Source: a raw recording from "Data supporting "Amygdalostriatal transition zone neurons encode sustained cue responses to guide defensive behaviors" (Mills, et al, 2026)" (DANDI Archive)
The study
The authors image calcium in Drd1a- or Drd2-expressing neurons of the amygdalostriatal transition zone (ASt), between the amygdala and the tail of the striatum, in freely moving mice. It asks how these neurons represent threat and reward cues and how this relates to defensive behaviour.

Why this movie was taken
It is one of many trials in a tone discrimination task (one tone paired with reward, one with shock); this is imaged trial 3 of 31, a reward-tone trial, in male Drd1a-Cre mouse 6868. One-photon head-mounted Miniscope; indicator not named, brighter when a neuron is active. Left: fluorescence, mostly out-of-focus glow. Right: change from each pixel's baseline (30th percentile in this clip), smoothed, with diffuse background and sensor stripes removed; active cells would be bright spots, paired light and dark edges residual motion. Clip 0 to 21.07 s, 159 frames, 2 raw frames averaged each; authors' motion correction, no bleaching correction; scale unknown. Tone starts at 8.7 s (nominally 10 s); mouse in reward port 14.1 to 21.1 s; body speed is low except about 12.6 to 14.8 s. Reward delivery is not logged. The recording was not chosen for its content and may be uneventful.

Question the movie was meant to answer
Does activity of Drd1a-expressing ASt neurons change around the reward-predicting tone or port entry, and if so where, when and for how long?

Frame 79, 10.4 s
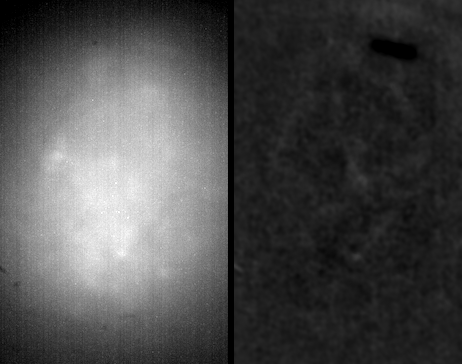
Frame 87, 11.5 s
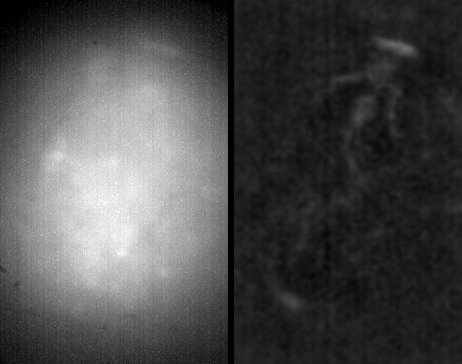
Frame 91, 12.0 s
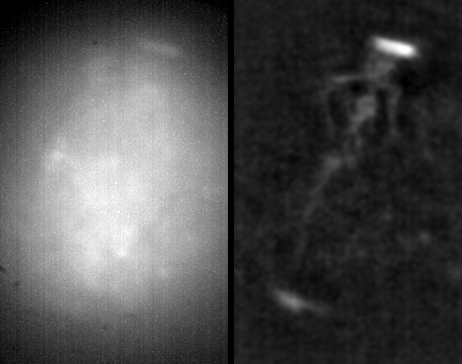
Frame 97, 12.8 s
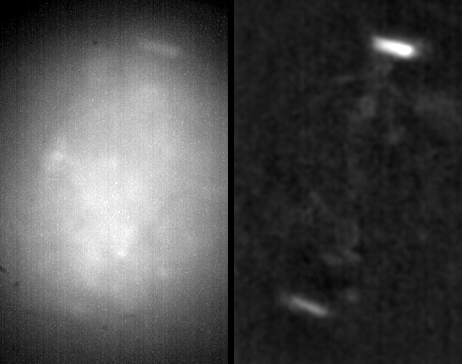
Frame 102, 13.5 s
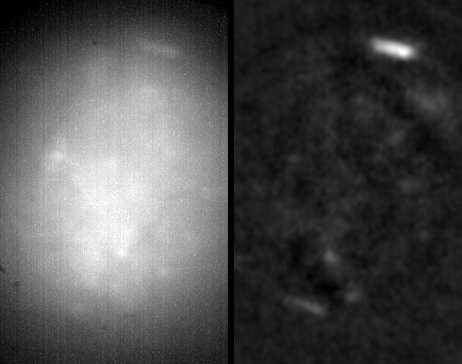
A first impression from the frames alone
A cross-field group of structures switches on about 2.5 s into the reward tone, before movement, in a staggered order. Seen in the frames: the rim source, thin branches, a curved and then a straight strand, and the sources at the opposite rim become visible together at about 11.3 s. The earlier notes measured staggered peaks: the first opposite source and straight strand near 12.0 s, the branches near 12.1 s, and the angular loop, second opposite source and rim source near 12.3 to 12.4 s. Body speed rises only at about 12.6 s, tissue shift was about a tenth of a pixel, and the rim source was on a flat floor beforehand. Inference: a small Drd1a ensemble was recruited by shared input during anticipation or movement preparation rather than by tone onset. At 19.2 s the rim source and its upper branches return while the opposite sources, long strand and loop do not. The ensemble is therefore not one fixed optical pattern, and its membership may depend on context. One trial cannot exclude coincidence.

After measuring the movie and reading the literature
Edge spots and thin strands brighten almost together
In one reward trial, about two and a half seconds into the tone and before the mouse walked, spots at opposite edges of the view and thin strands between them brightened within about a second; some strands may be branches of those cells, so this is better read as a few neurons active close together than as a large ordered ensemble.

Tests that could not be run come first. The claim of a tone-related ensemble needs this mouse's other trials, aligned to tone, movement and reward; none was available. Two tests of my own reading came out against it. The filaments are not joined to the opposite sources by visible fluorescence (gaps of 108 and 40 px), and three other filament episodes in the clip show no step in those sources.

What is seen: in one event, a rim source begins to brighten at 11.20 s, 2.5 s into the tone. Branches beneath it follow, then an opposite source at 11.3-11.5 s, a strand at 11.87 s, and a loop with a second opposite source at 12.14 s. Body speed was zero until the bin starting at 12.6 s. The order survives removal of temporal smoothing; tissue shift was about 0.14 px. Averaging of raw frame pairs limits timing to about 0.13 s. The excerpt hides what preceded the clip, which matters because the rim source opens it already bright. Rigid projection and background subtraction could not create sources seen in unsubtracted fluorescence, but decay ranking depends on subtraction: without it the strand fades no faster than its source.

What is inferred: both central filaments (2 of 2) step with one particular opposite source (joint p=0.0023), although the loop also tracks the rim source. K008 shows a strand rising with a nearby soma and fading sooner, also after flank subtraction, though it ends 25 px from the soma centre. So some filaments may be processes of the sources, leaving about three cells; I give this about 45%. That the signal is neuronal I give about 85% overall, since filaments were not dark beforehand, though vessels are not excluded.

The tone link is untested. Strand and opposite-source patterns are partly present at the clip start, before the tone. The 0.002 circular-shift result used regions drawn from the event. Onset leads nominal reward delivery, 11.7 s, by 0.4-0.5 s, but delivery is not logged and head movement not measured. The partial return at 19.2 s shows that rim and opposite sources can be active separately; it does not show context dependence.

The paper reports reward-cue-excited Drd1a neurons on averages. Nearest opened papers are PMC11057506, unreliable recruitment and subset coupling in a tone-reward task, and PMC6338468, faster decay in striatal neuropil than in somata. What remains new is one trial's appearance in ASt, useful mainly as a caution about counting strands and spots as separate cells.

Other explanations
1. Seven separate elements forming an ordered ensemble: not excluded, since filaments are not visibly joined to sources; but one event cannot show a repeatable order (15%).
2. Blood vessels (plasma gaps, vasomotion): geometry fits, and filaments without sources fit; absence of prior shadow and step timing with sources speak against (10%).
3. Lens ghost or scatter: rim and opposite sources are near point-symmetric about the lit-area centre (inference from centroids); different onsets and the 19.2 s return without opposite sources speak against (4%).
4. Residual motion or processing: shift 0.1-0.2 px, no paired edges on the filaments (1%).
Why then: chance coincidence about 35%, reward-related (anticipation or delivery) about 35%, movement preparation about 30%; not separable. Onset leads nominal delivery (3 s after tone, 11.7 s) by 0.4-0.5 s, but delivery is not logged and head movement not measured.

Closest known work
PMC11057506 (opened, passages), nearest for the ensemble claim: sparse striatal neurons in a 10 s tone-reward task; unreliable recruitment, weak distance-independent correlations, some coupling of subsets during conditioned behaviour. Differs: dorsal striatum, operant, many trials.
PMC6338468 (opened, passages), nearest for the filaments: striatal cholinergic neuropil through a GRIN lens decays faster than somata (median 2.32 vs 4.35 s). Differs: field-wide neuropil, another cell type, no single processes.
PMC13592531 (opened, passages): same dataset; averaged CS-reward responses of Drd1a neurons.
PMC9203051 (opened, passages): D1 neurons of olfactory tubercle represent reward-predicting odours.
PMC10838304, PMC12048154 (abstracts only): GRIN edge aberrations.
Left as new: only the appearance, in one trial, of resolved filaments with nearly simultaneous edge sources in ASt.

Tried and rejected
Vessel shadow and motion: no support. Removing display smoothing: order survives. NMF, 5 components: did not separate cells, so it does not support the three-cell count. Continuity of filament to source: came out against. Sources stepping with other filament episodes: 0 of 3, against. Decay without background subtraction: strand advantage lost. K010 process kinetics: inconclusive. K008 re-activation of the strand region at 24-27 s: template r at most 0.45 and image shift up to 3.15 px, a different bright spot rather than the strand. Not runnable: the other trials of this mouse.

